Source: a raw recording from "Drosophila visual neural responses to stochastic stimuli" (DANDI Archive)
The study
The authors alter ion channel expression in single cell types of the Drosophila motion-detection circuit and ask how the timing of excitatory and inhibitory inputs sets the speed tuning of the direction-selective T4 and T5 cells. T4 receives excitation from Mi1 and Tm3 and inhibition from Mi4 and CT1.

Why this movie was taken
It is one of many recordings of visual responses; this one is a control female with no manipulation listed (Mi1_GC6f). Other Mi1 recordings come from controls or from flies with slowpoke overexpression or para RNAi in Mi1. One panel shows two-photon fluorescence (930 nm excitation) of GCaMP6f in Mi1 neurons in the optic lobe of a living fly; it brightens as calcium rises. The clip covers 0 to 59.69 s in 195 frames, each the average of 4 raw frames (about 0.31 s), so faster changes are blurred; times assume 13 Hz. It is an excerpt (raw frames 2535-3314 of 11576), with 1 px smoothing, fixed contrast and 2x enlargement. Stored frames appear already motion-corrected, so jumps or black margins may occur; bleaching is uncorrected. Stripes or uniform flicker are probably stray stimulus light. The stimulus during the clip, the scale and the orientation are not recorded; no structures are labelled.

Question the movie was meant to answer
How does calcium in control Mi1 neurons change over time during a session with visual stimuli, and where in the field?

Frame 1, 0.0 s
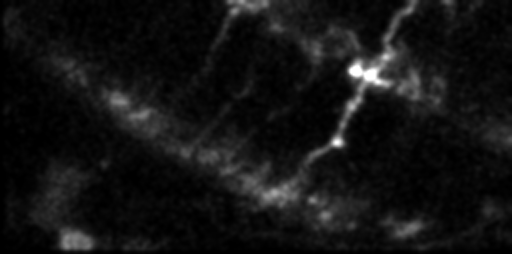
Mi1 neurons are columnar cells of the medulla, about one for each point in visual space, so a row of them carries a map of the image. In other work, each Mi1 runs a neurite across the layers, with arbors mainly in M1, M5 and M9/10. Light increments reduce glutamate release from L1, which relieves inhibition through the glutamate-gated chloride channel GluClα; GABA acting on Rdl also contributes, because Mi1-type cells keep their light-increment responses when GluClα is lost from single cell types (PMC6845231). Mi1 then depolarises, calcium enters, and its terminals release acetylcholine onto T4 dendrites in M10. The time course of that calcium matters because T4 compares inputs with different delays. This control recording shows the unmanipulated Mi1 signal, against which changes in potassium (slowpoke) or sodium (para) channels can be judged.

Here GCaMP6f outlines one beaded neurite with side branches and bright swellings, crossing between a patchy arbor layer and a long oblique band of pooled processes. These are probably two Mi1 layers, perhaps M5 and either M9/10 or M1, but the orientation is unknown. The compact body beyond the band may be a soma. The neurite outshines its fainter neighbours, which could mean high calcium, stronger expression or a better fit to the imaging plane. One frame cannot separate these; only later changes in brightness will reveal activity.

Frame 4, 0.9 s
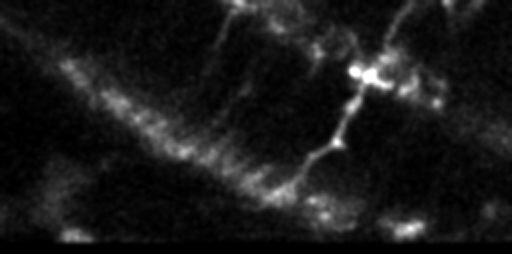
The Mi1 population is probably starting a shared calcium rise, but the brain also moved, so only the end of this interval bears on activity. Around 0.3 s the processes blur, and the thin neurites between the layers and the far stretch of the bright neurite fade for a frame or two while the neurite's junction with the band brightens. Probably the tissue moved in depth, so these first changes are not evidence of calcium.

From 0.6 to 0.9 s the same processes hold their positions, yet almost all of them brighten: the oblique band by about a fifth to a half, the isolated terminal beyond the band's near end by two thirds, and the opposite arbors and thin neurites as well. The bright neurite's swellings are close to saturation, but its shaft and bead are not, and they gain about a quarter. If calcium is rising, a light increment reaching many columns could depolarise their Mi1 cells together and load both layers and the neurites joining them. The diffuse patch beyond the band gains more than a third, so a general brightness change cannot yet be excluded; a repeated rise without movement would favour activity.

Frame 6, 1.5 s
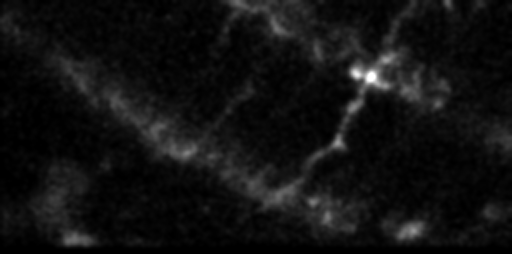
The Mi1 cells are probably clearing calcium together, ending the shared rise suspected at 0.9 s. The oblique band loses much of its signal by 1.2 s and more by 1.5 s, about half in all, while the opposite arbor layer and the whole length of the bright neurite fade too. Its swellings drop out of saturation, except for the brightest one at the arbor, so this neurite's brightness was at least partly calcium.

A fall over a few hundred milliseconds fits GCaMP6f decay once the cells repolarise: calcium channels close, and pumps and exchangers extrude the ion. In other work Mi1 calcium jumps at light onset and then falls to a lower sustained plateau while the light stays on (PMC13211874), so the light need not have dimmed for part of this decline. Potassium channels such as slowpoke could help set this decay, but this recording alone cannot show that.

Focus may still contribute. One faint neurite between the layers and the diffuse patch beyond the band lose only about a sixth, and some fine branches change shape, so the decline is not purely calcium.

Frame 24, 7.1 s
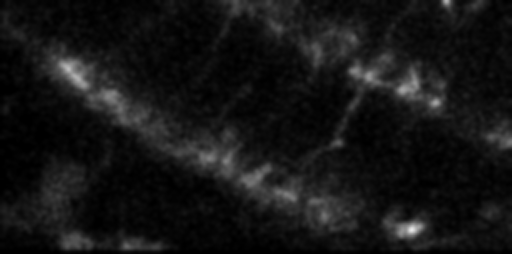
The Mi1 population goes through a run of brief shared changes, probably calcium, and ends on a broad rise while the once-dominant neurite sinks to a lower level. Both layers dim by 2.5 s, rise at 3.1 s, drop at 3.7 s, recover from 4.0 to 4.6 s, drop again at 4.9 s and reach a low near 6.5 s. Most of these steps take one or two averaged frames and carry the band, the opposite arbors and the neurite together, as expected if light depolarises many columns and calcium is then cleared. In the drops at 3.7 and 4.9 s, the band and the neurite's shaft each lose roughly 20 to 50%.

From 6.5 to 7.1 s the far stretch of the band triples, the isolated terminal nearly doubles and arbors beside the swellings gain half. The image is also softer and other branches appear, so a depth shift probably adds to this last rise.

The neurite shares these steps but not the general level: its swellings lose more than half between 4.6 and 6.5 s and regain little by 7.1 s, while its outer stretch nearly disappears. That is slow for GCaMP6f decay after a brief response, so it is probably also drifting out of the focal plane.

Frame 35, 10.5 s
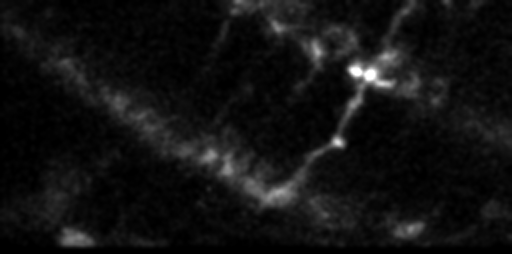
Different groups of Mi1 terminals light up in turn, and then the first neurite returns on top of a smaller shared rise; calcium and refocusing probably both contribute. The rise seen at 7.1 s subsides in the band's far stretch and the isolated terminal by 7.7 to 8.3 s. Terminals in the near part of the band do the opposite: they brighten about threefold between 7.4 and 8.0 s and stay bright until 9.2 s. These columns may be seeing more contrast than the others, but the change in branches also fits a new depth.

At 9.2 s, other stretches of the band, the isolated terminal and patches of the opposite layer brighten, and all dim by 9.8 s, as brief depolarisation and calcium clearance would produce. The compact body brightens too at 9.2 s, so a small depth shift is likely as well.

At 10.2 s the neurite's bead more than doubles within one averaged frame while the band gains a fifth to a half. By 10.5 s the band eases and the neurite keeps rising until its swellings saturate. Its outer stretch and its junction with the band return with it, which supports the view that it had left the focal plane, although extra calcium in this cell remains possible.

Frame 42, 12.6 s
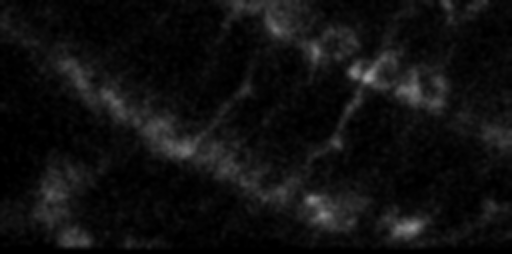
The calcium-bright neurite fades while neighbouring Mi1 processes gain signal, more likely because the focal plane is drifting again than because activity passes between columns. Its swellings leave saturation between 10.8 and 11.1 s, then the neurite dims more gradually until its outer stretch and its junction with the band are almost lost at 12.6 s. Meanwhile another neurite, joining the middle of the band, becomes continuous by 12.0 to 12.3 s, and the terminals past the band's near end and the diffuse patch brighten over about a second. Different cells' thin shafts swapping in this way suits a small depth change.

The first drop is quick, leaves the shaft's shape intact and comes while the band gains, so calcium clearance in this one cell may contribute to it.

Shared calcium changes are probably superimposed. The isolated terminal brightens strongly from 11.7 to 12.3 s. At 12.6 s the band, both neurites, the swellings and the isolated terminal all lose about a fifth to a third within one averaged frame. The terminals past the near end and the arbors beside the swellings barely follow, so the fall is broad but not uniform.

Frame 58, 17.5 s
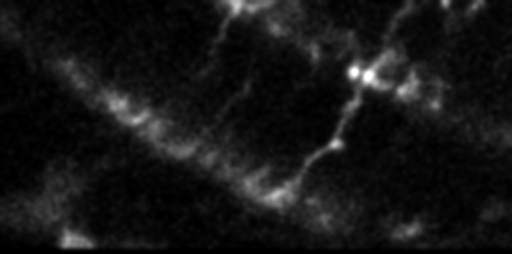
Two Mi1 neurites share a brief rise that is probably calcium, nearly all processes then dip together, and a strong but selective rise ends the interval. By 13.5 s the neurite with paired swellings and the one joining the middle of the band brighten together. The swellings dim by 14.2 s while the second neurite stays bright. At 14.8 s almost everything falls within one averaged frame, the band and the second neurite by about two fifths, and a weak recovery near 15.7 s fades again by 16.3 s. Shared repolarisation and calcium clearance fit these changes.

At 17.2 s the first neurite's bead more than triples in a single averaged frame, and by 17.5 s its swellings saturate and its shaft is bright along its whole length. Its band junction, parts of the band and another process at the opposite layer rise too. The far stretch of the band and the second neurite gain little, and the isolated terminal dims by 17.5 s, so this is not a uniform population response. Columns seeing different contrast could produce it. A change of depth could too, because the compact body and a process that had been faint brighten at the same time.

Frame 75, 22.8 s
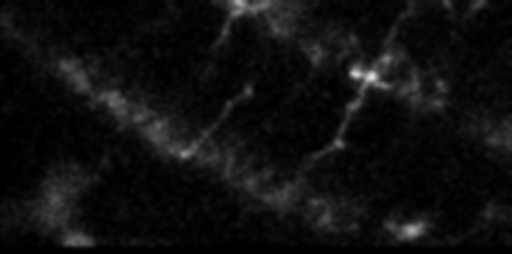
Several Mi1 cells probably hold high calcium for about three seconds, from 19.1 to 21.8 s, with a partial dip in the middle, rather than making one brief peak. From 18.8 to 19.4 s the neurite with paired swellings doubles in brightness along its shaft, and its band junction, much of the band and another neurite at the opposite layer rise with it. Depolarisation spreading through each cell could open calcium channels in both layers, as light reaching several columns would produce. The signal eases near 20.9 s and regains most of its strength by 21.2 to 21.8 s. Everything then falls over about a second, the first neurite's shaft by half while remaining sharp, so calcium clearance probably contributes.

Slow depth drift probably runs underneath. The compact body by the diffuse patch climbs from 17.5 s, stays bright until about 20.9 s and fades by 22.8 s, too slowly for single GCaMP6f responses. The neurite joining mid-band, nearly lost at 19.4 s, returns by 21.2 to 21.8 s while the others are still bright, so it does not simply oppose them. The isolated terminal flares at 20.0 s, nearly halves by 20.6 s and flares again, so part of the population changes faster than the plateau.

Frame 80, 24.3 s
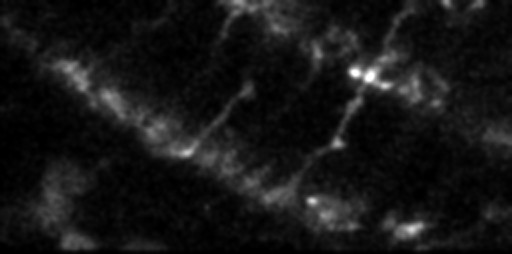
The Mi1 population is probably starting another shared calcium rise, this time with both traced neurites taking part. A smaller rise comes first: by 23.4 s the first neurite's paired swellings and mid-shaft bead brighten with the isolated terminal, then ease by 24.0 s. At 24.3 s the oblique band, the terminals past its near end, the arbors beside the swellings and both shafts gain roughly a quarter to a half within one averaged frame.

A light increment reaching many columns could depolarise these cells together and open calcium channels in both layers. Unlike near 19.4 s, the mid-band neurite and the first neurite's band junction stay visible and brighten together, so processes swapping in and out of focus explains this rise less well. The processes are no sharper than a frame earlier, so better focus is an unlikely source.

The diffuse patch beyond the band gains about a fifth, less than most of the Mi1 processes, and the isolated terminal does not change, so a uniform brightness shift does not explain the rise, although a small general component is possible. Only one frame shows the broad rise, so its duration is still unknown.

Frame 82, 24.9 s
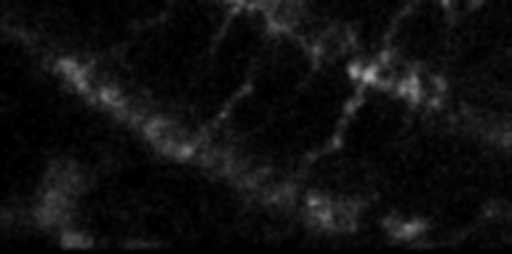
The Mi1 population probably lets its shared calcium rise fall almost at once, but a depth shift overlaps the end of the decline. By 24.6 s the oblique band, both traced shafts and the isolated terminal dim together, and the paired swellings leave saturation; by 24.9 s the band and both shafts have lost about a third to a half. If the cells repolarised, calcium channels would close, and pumps and exchangers could clear enough calcium for GCaMP6f to dim over these few hundred milliseconds. The diffuse patch beyond the band loses about a fifth, so a uniform loss of brightness is unlikely.

Calcium clearance does not explain everything. Details soften at 24.6 s; by 24.9 s the first neurite has lost its stretch into the band and the mid-band neurite's base has faded, while a fine branch becomes clear at the opposite layer. The arbor beside the swellings also stays comparatively bright. These differences suggest that the imaging plane moved toward other branches after the peak, so this fall cannot give a reliable Mi1 decay time.

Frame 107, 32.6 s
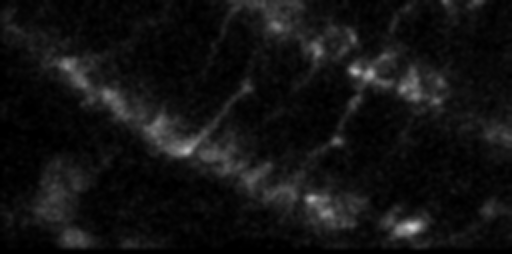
The Mi1 population goes through a rapid series of shared rises, probably calcium, rather than two isolated ones. Broad peaks come near 25.8, 26.8, 28.9, 30.8, 32.0 and 32.6 s, with low points at 25.2, 29.2, 31.7 and 32.3 s. At 25.8 s the first neurite's bead and shaft double and the oblique band gains with both shafts. At 28.9 s the band, the isolated terminal and the opposite arbors are bright together, and a third of the signal is gone one averaged frame later. The peak at 30.8 s is strongest in the terminals past the band's near end. Repeated light changes over many columns, each followed by repolarisation and calcium clearance, could produce such a series.

Depth changes underneath, and more slowly. The band's far stretch climbs until 27.7 s and then collapses. A jolt at 29.2 s overlaps the fall there, so that decline cannot be read as decay alone. A ring-shaped arbor and its thin shaft are clear from 28.9 to 30.8 s beside the first neurite. The mid-band neurite, faint from 27.4 s, is sharp down to its base at 32.6 s, so refocusing probably inflates the last rise there.

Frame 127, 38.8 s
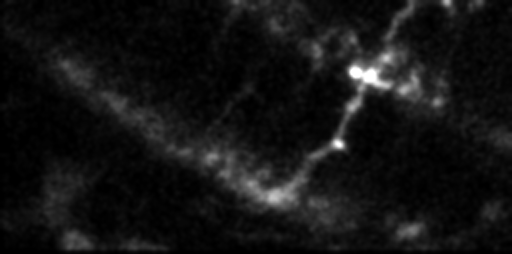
The Mi1 population drops to a shared low, makes two strong shared rises that are probably calcium, and then one cell dominates. The signal from 32.6 s subsides in steps; by 35.4 s the band, terminals and mid-band neurite are all faint. At 36.0 s the whole field gains half its brightness within one averaged frame, and the band, the opposite arbors, both shafts and the swellings take part. A second rise at 36.9 s favours the far half of the band, and all of it has gone by 37.8 s. Light increments over many columns, each followed by calcium clearance, could produce this pair. The diffuse patch also brightens, to about twice its usual level at 36.9 s, so it is not a steady reference and depth or general brightness may contribute there.

Between 37.8 and 38.8 s, the first neurite brightens from its outer stretch to its band junction, its bead nearly trebles and its paired swellings saturate, while the band's far stretch stays low. Its shaft and bead were already visible in place, so calcium probably contributes, perhaps from a local light increment. However, the junction reappears while the mid-band neurite is faint, as near 19.4 s, so refocusing probably inflates the gain.

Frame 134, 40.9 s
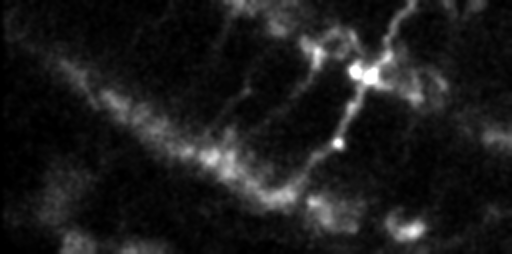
The Mi1 population is probably starting another shared calcium rise at 40.9 s, after a flicker of weaker changes, while the focal plane again drifts toward different cells. The oblique band dims at 39.1 s and only its middle and near parts recover by 39.4 to 40.0 s. At 40.9 s the whole band, including its far stretch, the terminals past its near end and the ring-shaped arbor gain signal within one averaged frame, the far half of the band by about three quarters. The diffuse patch gains only a quarter, so light-driven depolarisation across many columns fits better than a uniform brightness shift. The isolated terminal leads, already much brighter at 40.6 s. The field also jolts between 40.3 and 40.9 s and the image softens at the peak, so movement through other branches may contribute to it.

The slower changes look like refocusing: the ring-shaped arbor's thin shaft emerges gradually from 40.0 s, while the arbor beside the first neurite's swellings changes form. Those swellings stay saturated for about two seconds, and the neurite's shaft stays bright throughout, longer than expected after one brief calcium pulse. A better fit to the focal plane, sustained calcium or both could explain that.

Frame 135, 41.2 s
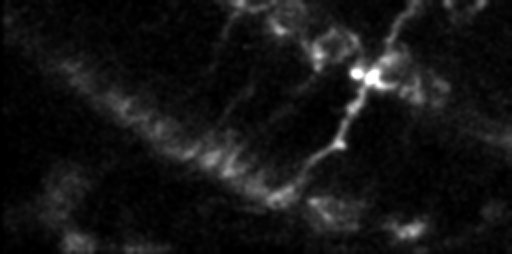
The Mi1 population probably lets the shared calcium rise of 40.9 s fall almost at once, while the brain shifts in depth. The oblique band dims along its length by about a third, including its far stretch, and so do the terminals past its near end and the isolated terminal. The band's individual branches become crisper as they dim, so blur alone does not explain the loss. Repolarisation followed by calcium clearance could produce it, and the diffuse patch again changes less.

Different branches also enter the plane. The ring-shaped arbor becomes sharply outlined while its thin shaft fades, another thin process extends from the opposite layer, and the isolated terminal loses part of its curved outline. The first neurite's shaft sharpens and stays bright although its bead dims, and its paired swellings remain saturated, hiding any change there. Because the broad rise lasted about one averaged frame and ended with this refocusing, activity and movement cannot be fully separated here.

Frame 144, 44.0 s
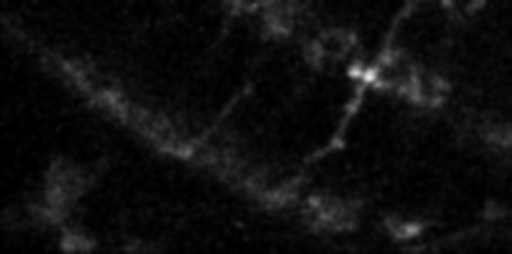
The Mi1 population settles into a low phase in steps, probably through calcium clearance, while a slower focal drift takes the first neurite out of the plane. At 41.5 s both layers lose a further quarter, and at 41.8 s they regain most of it within one averaged frame, the band's far half and the mid-band neurite by roughly half. Such a brief dip and return in both layers suits a short repolarisation between two light responses. The ring-shaped arbor and the oblique band dim again by 42.5 s; the arbor still shows its outline and the diffuse patch hardly changes, which argues against a uniform brightness loss. A weak rise may follow at 43.1 to 43.7 s in the terminals past the band's near end, but the nearer part of the band does not share it.

The first neurite declines more gradually, over nearly three seconds. Its paired swellings shrink out of saturation by 44.0 s, its bead dims, and its band junction fades. That is slow for GCaMP6f decay after one brief pulse. Meanwhile the mid-band neurite's shaft becomes continuous down to its base, the same exchange as before, so refocusing probably contributes. Slowly falling calcium in the first cell remains possible, because its shaft keeps its shape.

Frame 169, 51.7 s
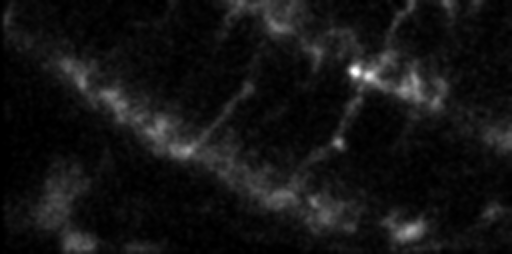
The Mi1 population swings between shared low and high phases, probably through calcium, while the tissue leaves and then regains much of its earlier depth. At 44.3 s both layers lose about a quarter within one averaged frame, one of the lowest points so far. By 45.5 s both layers, both shafts and the isolated terminal rise together, the band by about 60 to 140%, and the first neurite's swellings saturate again; half a second later the rise is mostly gone. A broad light-driven depolarisation followed by calcium clearance fits this well. A later, uneven rise keeps the band's far stretch bright from 46.5 to 47.7 s and the isolated terminal to 48.0 s.

By 49.2 s these dim together with the first neurite's shaft and swellings. The diffuse patch weakens too, so movement or a general signal loss contributes. The arbor beside the swellings instead keeps or raises its signal up to 51.1 s, perhaps because it lies deeper or belongs to a more active neighbouring cell. At 50.5 s the swellings look broader and less separate, as expected from another optical section. By 51.7 s they are compact and near saturation, the mid-band neurite is continuous to its base and the far band brightens with them, so a shared rise is plausible, though refocusing probably inflates it.

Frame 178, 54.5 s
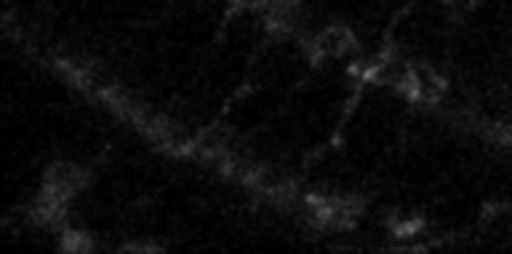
The Mi1 population flickers up and down together, probably through calcium, before sinking to one of the lowest shared levels of the recording so far. The rise of 51.7 s drops by a quarter at 52.0 s, returns at 52.3 s and drops again at 52.6 s, each within one averaged frame. The band, the paired swellings and the two traced shafts move in step, although the near part of the band hardly joins the first drop. A last, weaker peak at 53.8 s brings back the swellings, both shafts and the terminals past the band's near end. By 54.5 s the signal has nearly halved, with losses of about 40 to 60% in the band, the swellings and both shafts.

Both shafts stay traceable throughout and neither replaces the other, so repeated light-driven depolarisation and calcium clearance explain these changes better than the earlier focal exchanges did. The diffuse patch also follows some of the steps, falling by about a third from 53.8 to 54.5 s, so a smaller general brightness or focus change probably adds to them. At the minimum the band's branches keep their relative texture and the ring-shaped arbor its outline, so defocus is not the main cause of the low phase.

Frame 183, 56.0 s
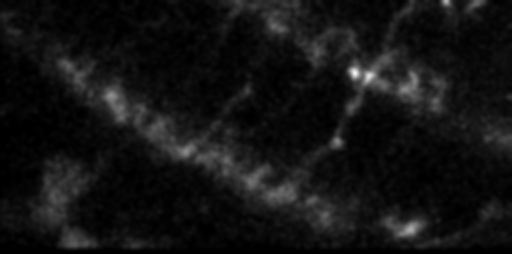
The Mi1 population probably leaves its low phase with a brief shared calcium rise and then a stronger one, the second partly produced by a changing focal plane. At 54.8 s the mid and near band roughly double within one averaged frame, and both traced shafts, the paired swellings and the opposite arbors gain about a third or more. The processes are no sharper than before, so returning calcium explains this better than returning focus. Details soften at 55.1 s and the swellings sink by 55.4 s, so this decline cannot be read as calcium clearance alone.

From 55.7 s the band's far stretch rises, and by 56.0 s its nearer stretch follows as the first neurite brightens along its length and its swellings more than double, just short of saturation. Light-driven depolarisation of several columns is plausible. The diffuse patch gains about half in the same time, however, so a general brightness or depth change contributes. The mid-band neurite's shaft, clear at 55.7 s, and the terminals past the band's near end fade as the first neurite's junction returns, the familiar exchange. Refocusing therefore probably produces part of this far-to-near order, which need not mean activity passing between columns.

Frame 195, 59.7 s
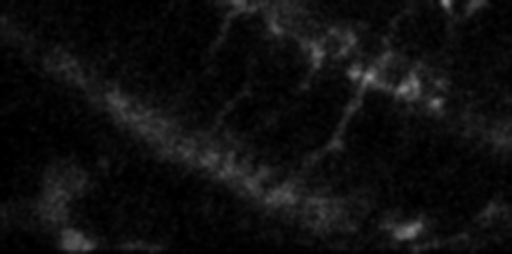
The Mi1 population probably drops into a brief low phase, then shares a strong calcium rise led by the first neurite, and ends low again. At 56.6 s the oblique band, swellings and isolated terminal lose about a quarter to a half while the diffuse patch loses less, as expected if the cells repolarise and clear calcium. By 57.5 s the first neurite's bead has more than trebled, its swellings are saturated, and its outer stretch, band junction, the adjoining arbor and the band have all risen.

The neurite's junction, bead and arbor were already visible in the dim phase and keep their form. The mid-band neurite gains too, by about half, and the diffuse patch does not change up to 57.5 s, so light-driven depolarisation explains this rise better than the earlier focal exchanges or a general brightness shift. At 57.8 s the mid-band neurite and the patch brighten further while the bead dims, so depth may be shifting by then. The band weakens at 58.5 s and partly recovers by 59.1 s, while the swellings stay bright.

By 59.7 s the first neurite and the near band fall most, and the isolated terminal holds its level. The junction and outer stretch fade as the bead softens. Calcium clearance is likely, but movement probably deepens this last drop.

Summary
Mi1 cells carry light-increment signals through the medulla to T4. In other work, reduced glutamate release from L1, with GABA acting through Rdl, lets them depolarise (PMC6845231); calcium enters and their terminals release acetylcholine. Here both visible layers, the oblique band and the opposite arbors, share many brief rises and falls that are probably calcium, each mostly lasting one or two averaged frames (0.3-0.6 s). The clearest peaks come at 0.9, 7.1, 24.3, 28.9, 36.0, 36.9, 40.9, 45.5, 52.3 and 57.5-57.8 s; the deepest lows at 2.5, 14.8, 35.4, 44.3, 49.2 and 54.5 s. No regular rhythm appears, as an irregular stimulus would predict, though the stimulus is unknown.

One neurite with paired swellings adds slower changes: it is very bright at 0-1 s, 17.2-22.2 s, 38.8-43.4 s and 57.2-59.1 s, and low near 6.5, 14.8-16.9, 49.2-49.8, 54.5 and 59.7 s. Slow depth drift explains part of this, because different thin shafts and the compact body brighten and fade over seconds. Yet the neurite also follows the brief shared changes, so some of its signal is calcium. Overall brightness shows no lasting trend.

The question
The movie answers the question partly. Control Mi1 calcium probably fluctuates within a second in both layers at once, strongest in the first neurite and in stretches of the band. Fast changes in the two layers are closely correlated (r about 0.85, no delay of a frame or more) and unrelated to sideways movement, and the brightest frames are not the sharpest, so simple motion or refocusing is an unlikely cause of most of them. The best cases are 0.9-1.5, 24.3, 45.5, 52.0-52.6 and 56.6-57.5 s, when the parts of the cells change together with their form largely kept. The diffuse patch is not steady: it follows the shared changes with about half their size and doubles near 37 s. Its smaller response argues against a purely uniform brightness change but not against a general contribution. Rises at 7.1, 9.2, 40.9 and 56.0 s are less secure because depth changed with them. Two of three other control recordings also show brief rises shared across the field. Without stimulus times, finer sampling or a depth control, neither visual tuning nor reliable decay times can be given, and saturation hides the largest peaks.

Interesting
1. The first neurite's swellings contain saturated regions from 17.5 to 22.2 s and again from 38.8 to 43.4 s, and exceed its shaft in most frames. They could hold prolonged calcium, have more calcium channels, or simply contain more indicator and sit well in the plane. Confidence is low for prolonged calcium. Co-expressing a calcium-insensitive red marker with volumetric imaging would separate these; tagged calcium channels would test local enrichment.

2. At 17.2 s this neurite's bead triples in one averaged frame while the mid-band neurite gains less than a fifth, and terminals in the near band brighten alone from 8.0 to 9.2 s. Neighbouring columns may see different contrast, or cells may differ in gain. Confidence is low to moderate, given drift. Mapping each cell's receptive field with timed local flashes, then repeating full-field flashes, would distinguish these.

3. An arbor beside the swellings forms a ring around a dark centre, clear at 12.6 and 44.0 s. Mi1 branches may surround other processes of the column. The shape is fairly certain, its meaning is not. A second label for L1 or other columnar axons, or comparison with electron microscopy reconstructions, could identify the centre.

